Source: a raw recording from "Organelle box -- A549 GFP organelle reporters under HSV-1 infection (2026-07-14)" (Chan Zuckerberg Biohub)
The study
Live A549 human lung adenocarcinoma cells, each well carrying one GFP-tagged organelle marker, were left uninfected or given mCherry-tagged herpes simplex virus 1 (HSV-1) at MOI 3 and imaged on a spinning-disk confocal.

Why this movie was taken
It is one field of many in a collection pairing organelle reporters with infection; this one is an infected well (D2), and uninfected fields with the same marker serve as controls. Top left: GFP, labelled EDC4 (P-bodies) by the archive; the name is doubtful, since the pattern matches ATG101 (autophagosome formation sites) on other plates and two lines may have been swapped. Top right: label-free phase, one plane. Bottom left: the virus's mCherry, one plane, a reporter of infected cells. Bottom right: Hoechst (DNA), one plane. Six frames at 0, 3, 6, 9, 12 and 15 h after virus was added; 0.351 µm per pixel. GFP is a maximum projection that may not span the full cell depth. Fluorescence is shown with gamma 0.7 and fixed contrast, and the brightest parts can saturate. Bleaching, drift and focus are uncorrected. Cells can move, divide or detach unseen between frames.

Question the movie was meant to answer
Do the GFP pattern, cell shape, nuclei and viral signal change over 15 h after virus addition, and if so when and in which cells?

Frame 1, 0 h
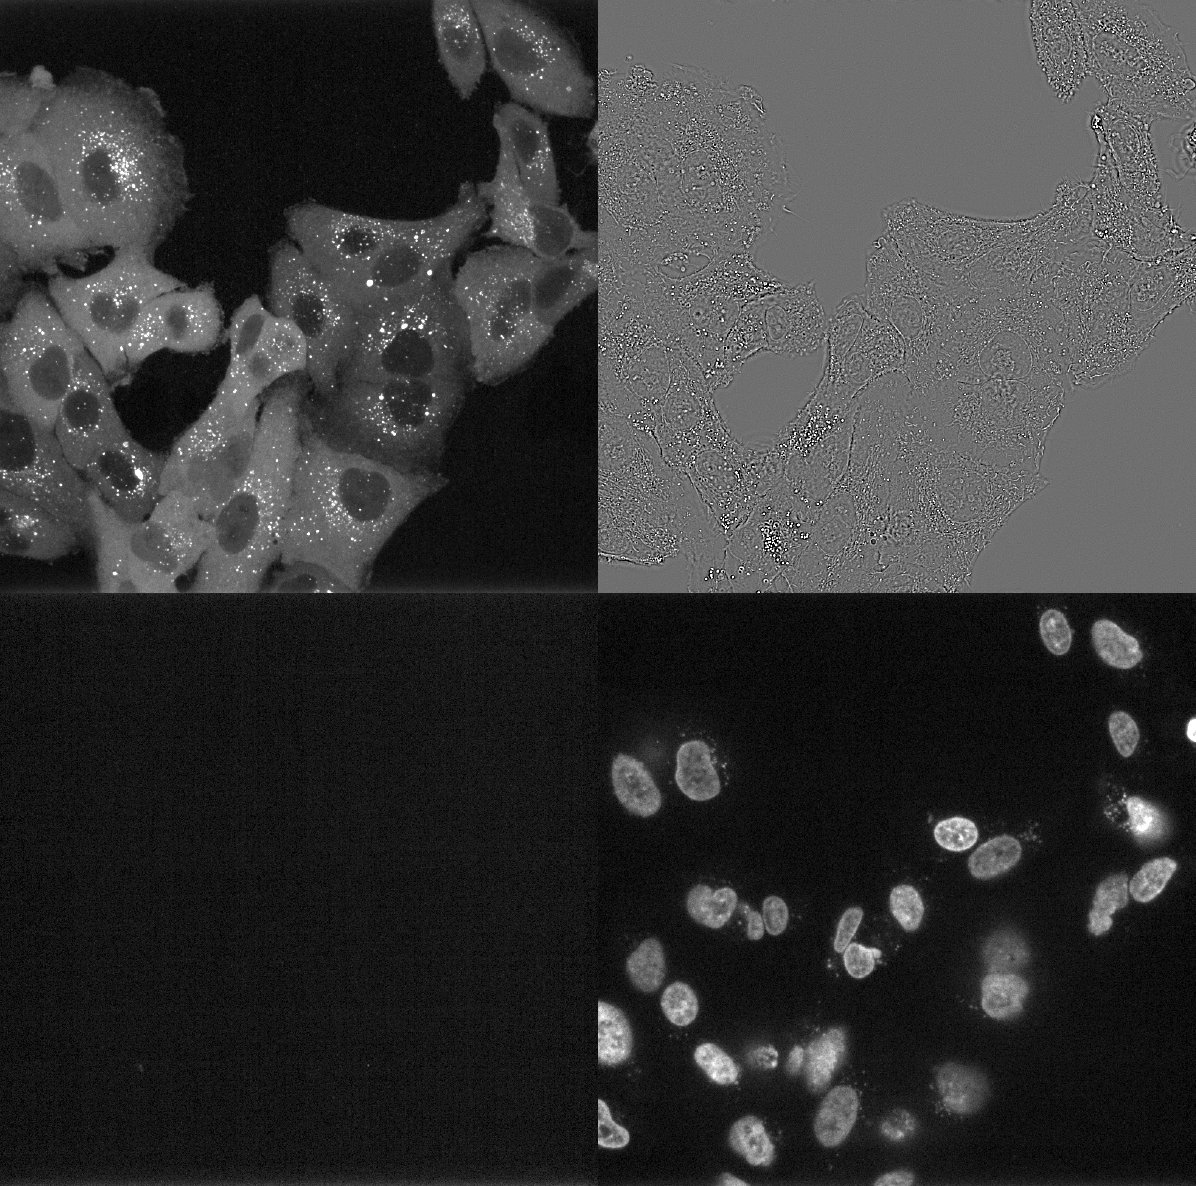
These A549 cells are alveolar-type carcinoma cells growing as flat, adherent islands, and at 0 h they are in their pre-infection state. The GFP-tagged protein is split between a soluble cytosolic pool, largely excluded from the nuclei, and dozens of bright puncta per cell, often crowded on one side of the nucleus. If it is EDC4, the puncta are P-bodies, condensates where mRNA is decapped and stored; if it is ATG101, a subunit of the ULK1 complex, they are sites where autophagosomes begin. The pattern alone cannot settle this. Puncta number and size differ between neighbours, so each cell is best compared with itself.

HSV-1 is known to deliver its genome to the nucleus, express genes in a cascade and build replication compartments there. Its vhs nuclease degrades mRNA and ICP34.5 restrains autophagy, so either marker could respond. No cell shows mCherry above background, as expected before viral genes are expressed; bound or entering virus would probably be too dim to see.

Cells are well spread with thin margins, and most nuclei are smooth and oval with textured chromatin. Some are lobed or fragmented, probably the line's own abnormality. One intensely Hoechst-bright nucleus at the edge of the field, in a rounded cell, is probably mitotic or dying, too early to blame on virus.

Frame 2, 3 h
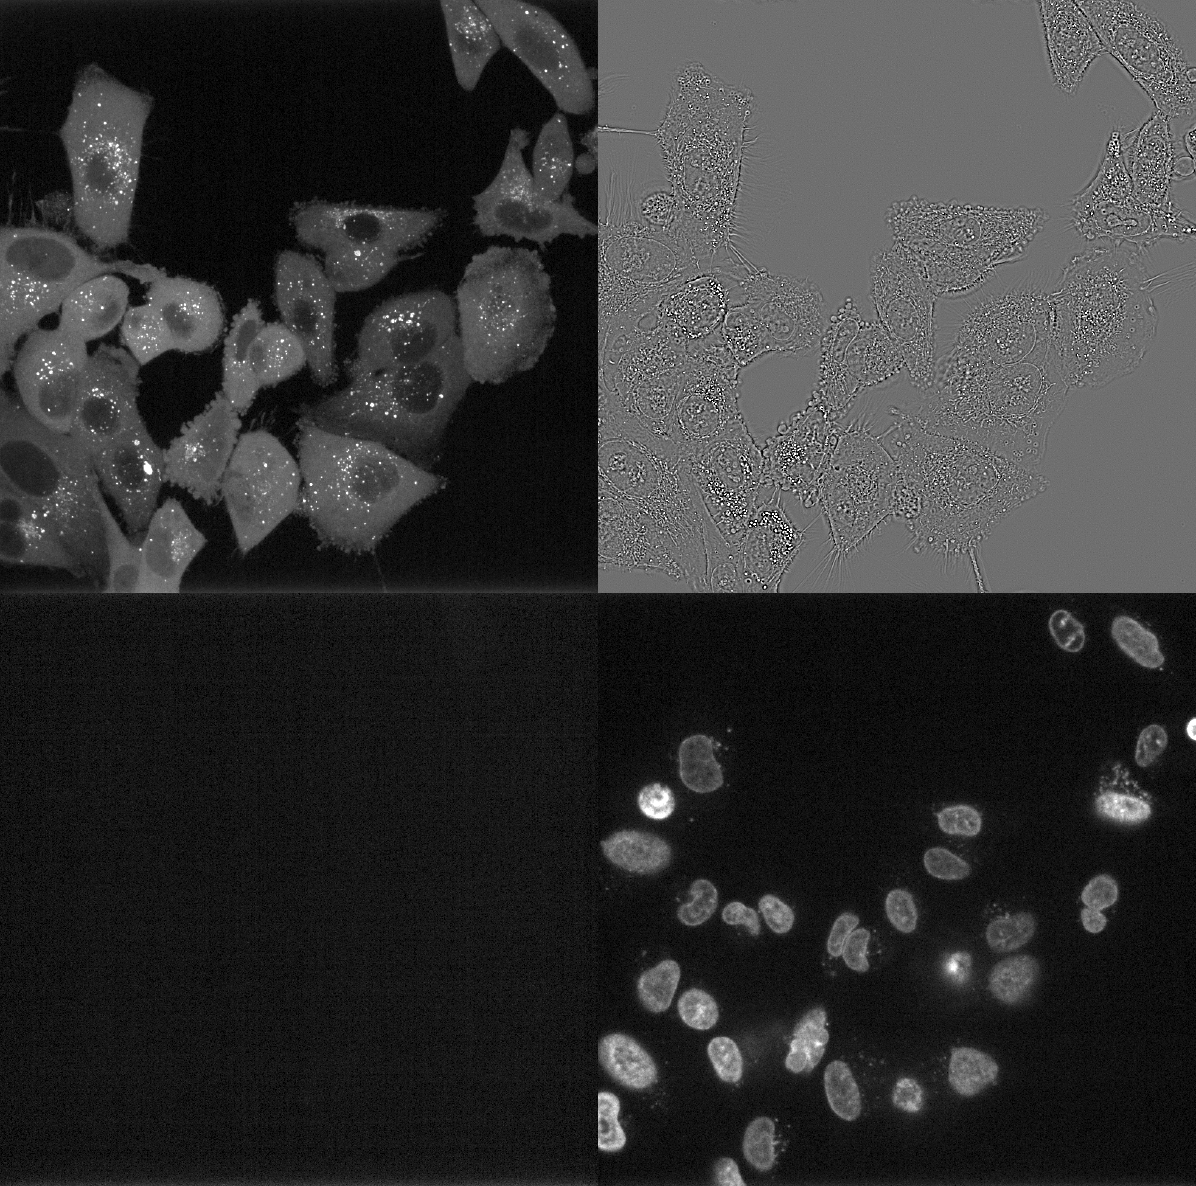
The cells are pulling in their margins and loosening from one another, while viral mCherry is at most a trace. Broad sheets have become smaller, separate bodies with scalloped or blebbed edges. Retraction fibres trail where they had been attached, gaps have opened within the island, and cell cover has dropped from about 58% to 45% of the field. This probably reflects actomyosin contraction with loss of adhesion, though no cytoskeletal marker is present. Uninfected fields with the same marker spread further over the same interval while other infected fields shrank, so infection or the inoculum is a likelier cause than imaging.

One cell at the upper right is just above background for mCherry across its whole outline, the first sign of viral gene expression here. Its nucleus is also the most altered: DNA has moved to the rim with a bar left inside, as when a replication compartment displaces host chromatin. Other cells are negative, which does not exclude infection, since the reporter may be expressed later or still be maturing. Most nuclei remain textured, though several look slightly paler at the centre than at 0 h, possibly the start of the same process. Puncta persist in nearly all cells, somewhat sparser in some, as in uninfected cells, so no viral effect on them is shown.

A small rounded cell at the left now has a condensed, bright nucleus, probably dying. The bright edge nucleus persists after 3 h, making death likelier than mitosis.

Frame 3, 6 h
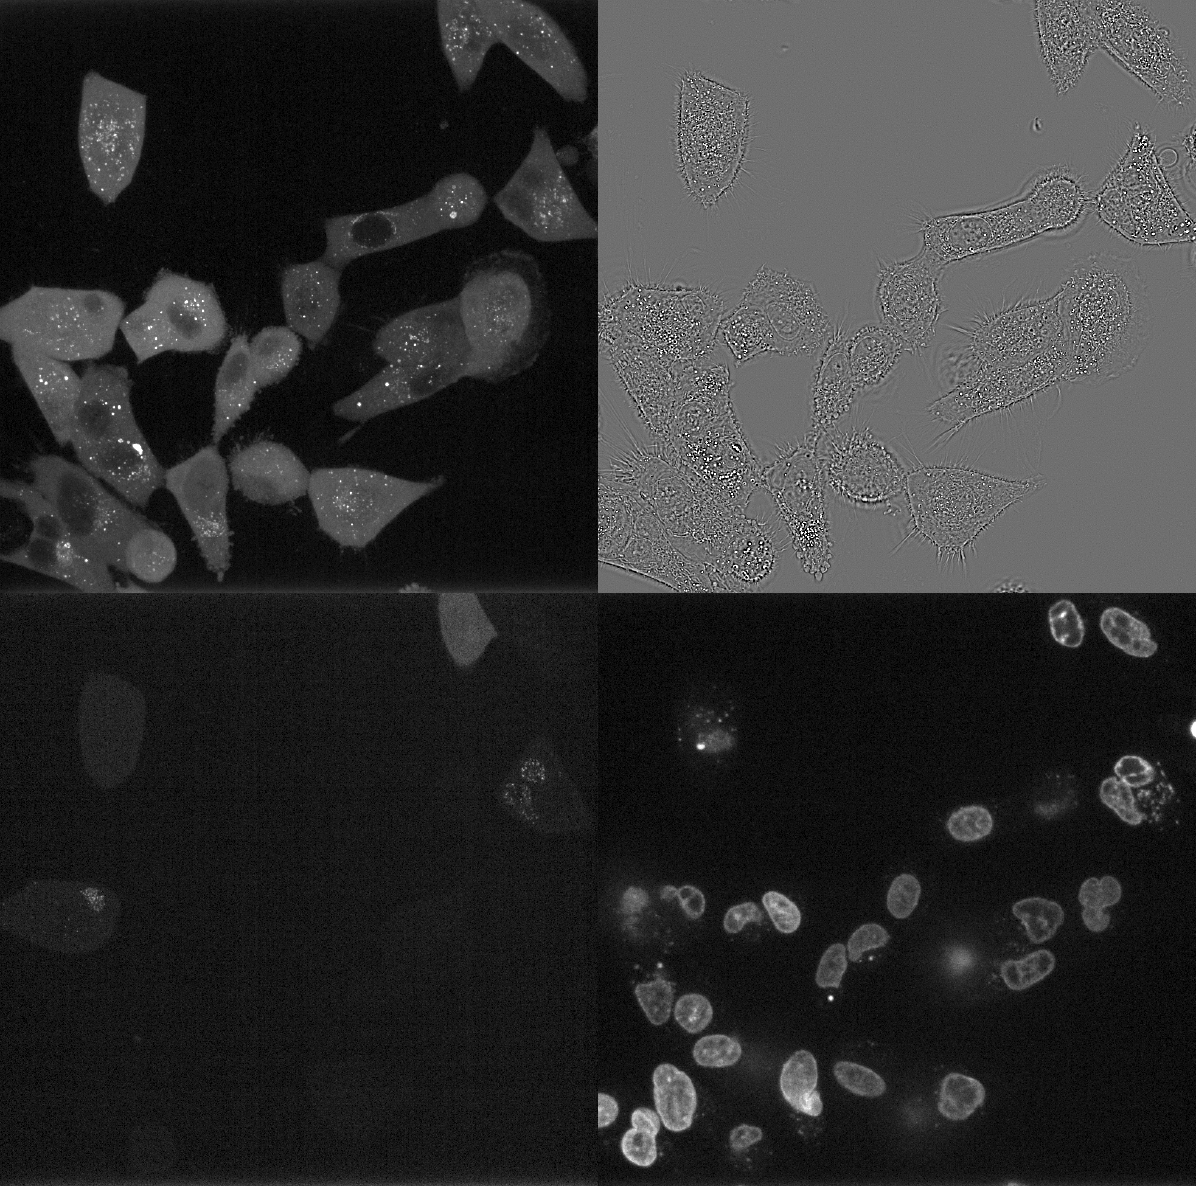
Viral gene expression has become visible in a minority of cells, in two forms. In a cell at the upper left, and more strongly in one at the upper right, mCherry fills the body diffusely. At the right and left edges a weaker diffuse signal is joined by foci over nuclei, as a tagged viral protein would form in replication or capsid-assembly sites; which protein carries the tag is not given. About four more cells are only just above background: the upper-right cell's neighbour, a binucleate cell right of centre, the triangular cell below it, and a round cell at the lower left. The strongest cell is the one with marginated DNA and a trace of mCherry at 3 h, so it is simply the furthest ahead. More nuclei now have bright rims and darker interiors, including those of the barely positive binucleate and triangular cells, so infection is probably wider than strong mCherry shows.

Cells keep contracting and thickening, with cell cover down to about 31% of the field, and some nuclei have left the focal plane. At the right edge, two nuclei that lay in separate cells at 3 h now share one outline with GFP puncta clustered beside them, through fusion or overlap. GFP is dimmer overall, but puncta hold about the same share of it and are about as dense per cell area as at 3 h, so they are not dispersing. Puncta persist in the mCherry-positive upper-left cell. The condensed cell at the left is gone, probably detached.

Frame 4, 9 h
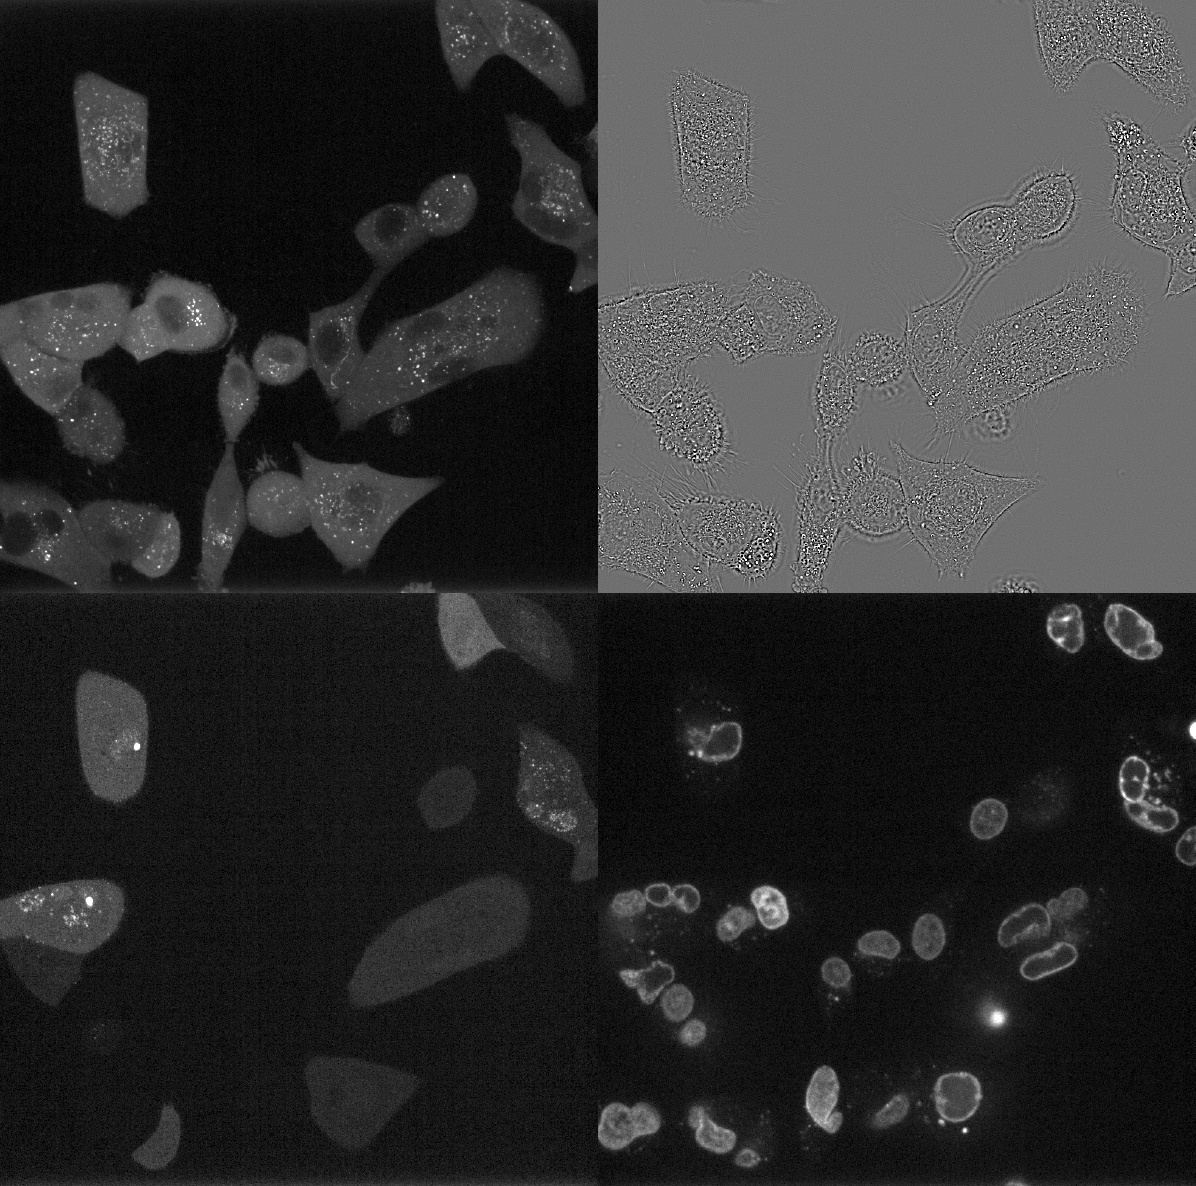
Infection has become obvious across much of the field. About a dozen cells now carry mCherry, covering roughly half of the cell area, brightest in those positive at 6 h, and most with nuclei in focus have DNA pressed into a rim around a dark interior, as expanding replication compartments would do. Several mCherry-negative cells keep filled nuclei, so the two readouts now agree better. mCherry makes compact, bright foci over nuclei in the upper-left and left-edge cells, while in the right-edge cell puncta also scatter through the cytoplasm; if the tag is on a capsid or virion protein, this may be particles leaving the nucleus.

At right of centre, the dim, already binucleate cell that was faintly positive at 6 h and its brighter-GFP, mCherry-negative neighbour with a bilobed nucleus have become one smooth body with three nuclei. GFP is even and mCherry is equal at both ends, so the two cytoplasms have probably mixed by virus-driven fusion, though overlap cannot be fully excluded.

GFP puncta remain abundant, and are no sparser in mCherry-positive cells than in negative ones. Several mCherry-negative cells are rounded or spindle-shaped while many positive ones stay spread, so contraction does not track the reporter cell by cell; some negative cells may be infected but not yet expressing it.

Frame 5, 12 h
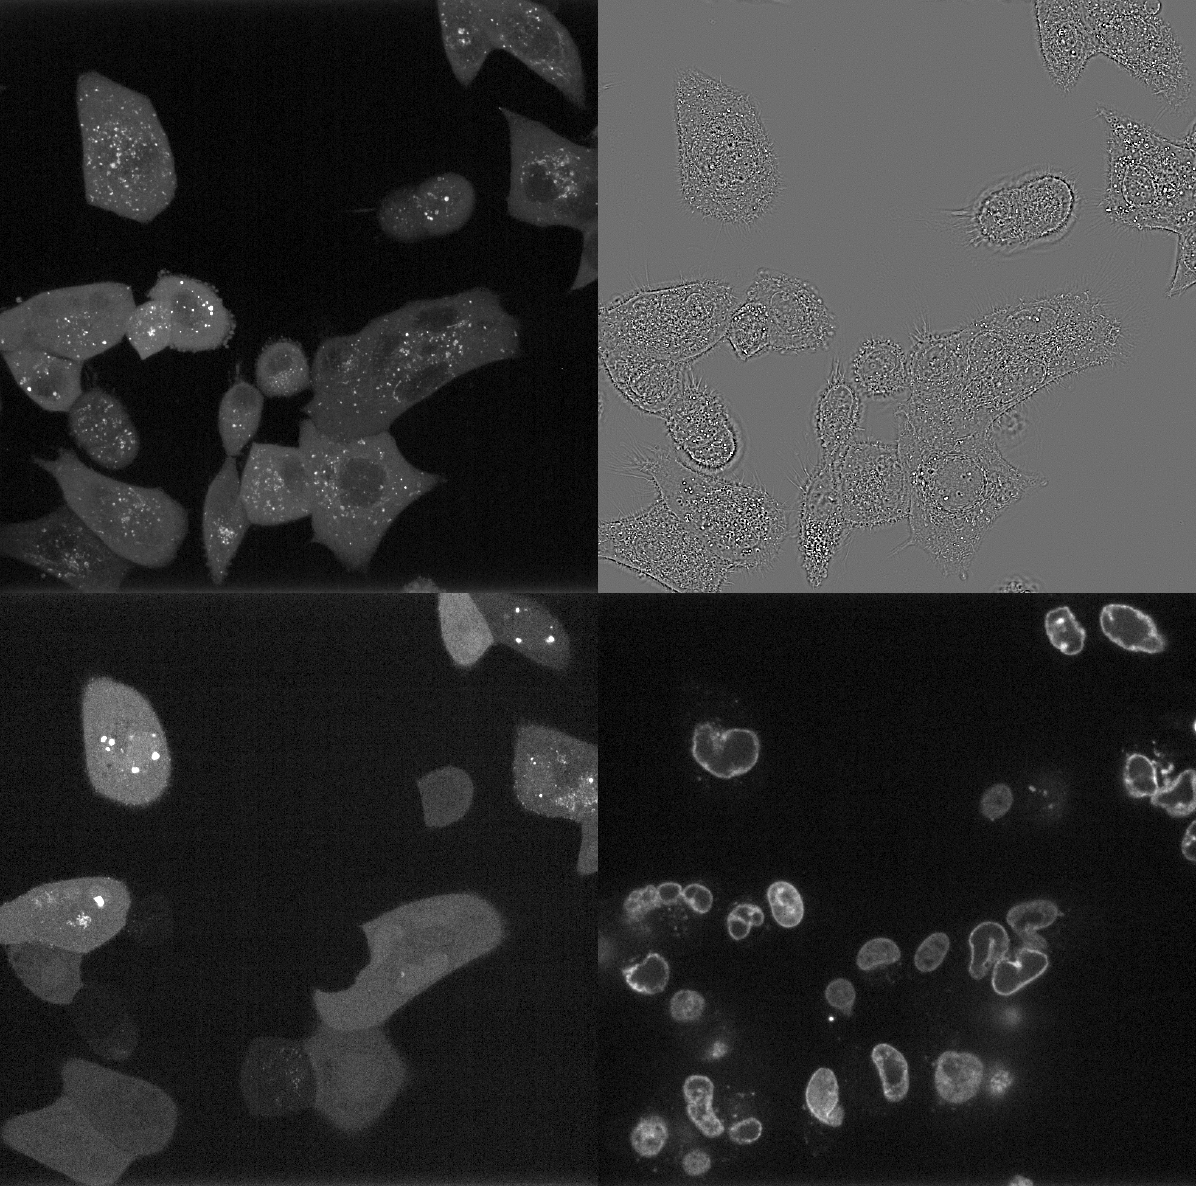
Infection is advancing in the cells already positive while new cells join in, so about 70% of the cell area now carries mCherry. mCherry has risen in the upper-left cell, and large foci now lie over or against its DNA-rimmed nucleus. A top-right cell that had no such foci at 9 h now has them, so diffuse signal can precede focal accumulation, perhaps of capsid or another tagged viral protein, or of the tagged protein clumping, as some capsid tags do (PMC3432071). The lower-left cells have turned positive, as has the neighbour of the triangular cell, faintly, with its DNA now rimmed.

At lower left, the mCherry-positive crescent and its formerly negative neighbour now form one body with two nuclei and nearly even mCherry, probably by fusion. A sharp step separates this body from a third, newly positive and slightly brighter cell, so those two have not mixed. Beside the multinucleate cell, mCherry also stops sharply at an adjoining negative cell despite close contact.

The triangular cell's nucleus looks filled rather than rimmed; a focal change is likelier than reversal. Several cells have spread again, including a round one, so early contraction was partly reversible, although total cell cover is still only about 31%. GFP puncta persist; in the bright left-centre pair they have scattered from one perinuclear cluster.

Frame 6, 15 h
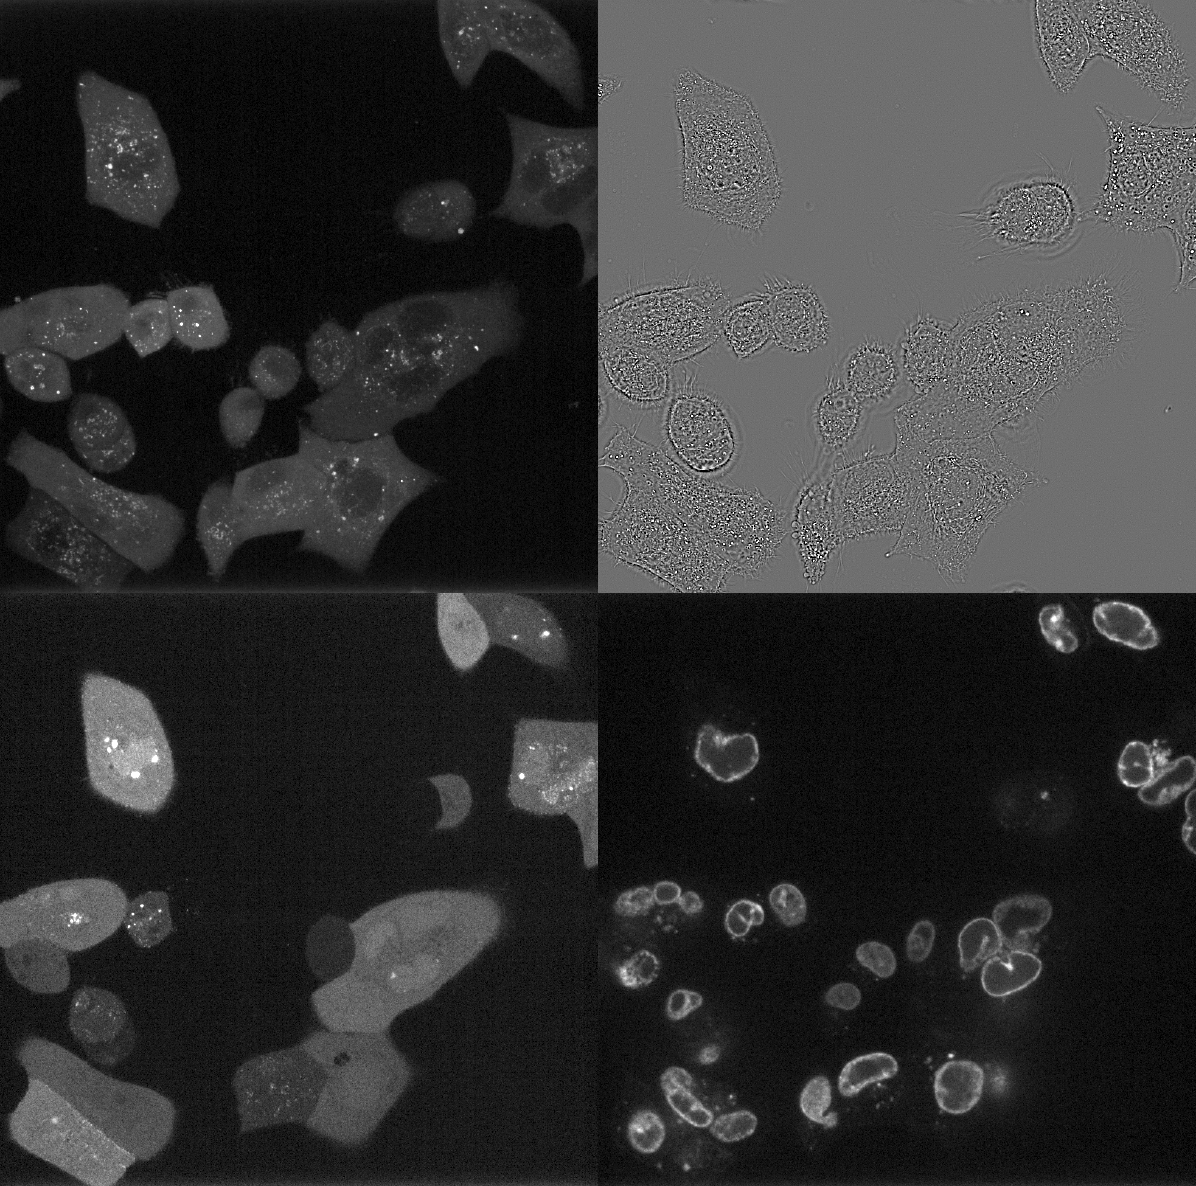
Infection is still gaining cells, and those already infected keep building viral product without visibly lysing; about 86% of the cell area is now mCherry-positive. mCherry has risen in the upper-left cell and the multinucleate cell, where it is slightly stronger over the nuclei than in the cytoplasm. The small cell beside the left-edge cell, whose nucleus was already rimmed at 12 h, has gone from near background to clear puncta. In the rounded body below, faint mCherry has strengthened into many fine puncta and a nucleus that was filled is now rimmed. These could be late-starting primary infections or spread from neighbours.

The cell against the multinucleate one is now faintly positive but its border remains sharp, so it probably expresses virus itself rather than sharing cytoplasm. At lower left the step beside the two-nucleus body has steepened, because the third cell has brightened faster. Within the body itself, mCherry stays nearly even around both nuclei, which keeps fusion of the earlier crescent and its neighbour plausible while showing that the third cell has not joined them. The triangular cell's nucleus is rimmed again, supporting a focal lapse at 12 h.

GFP puncta persist in strongly positive cells. One rounded mCherry-negative cell has lost most of its puncta, while its rounded neighbour keeps a similar number that look dimmer, perhaps through rounding, focus or stress. No loss of the marker tracks the viral reporter.

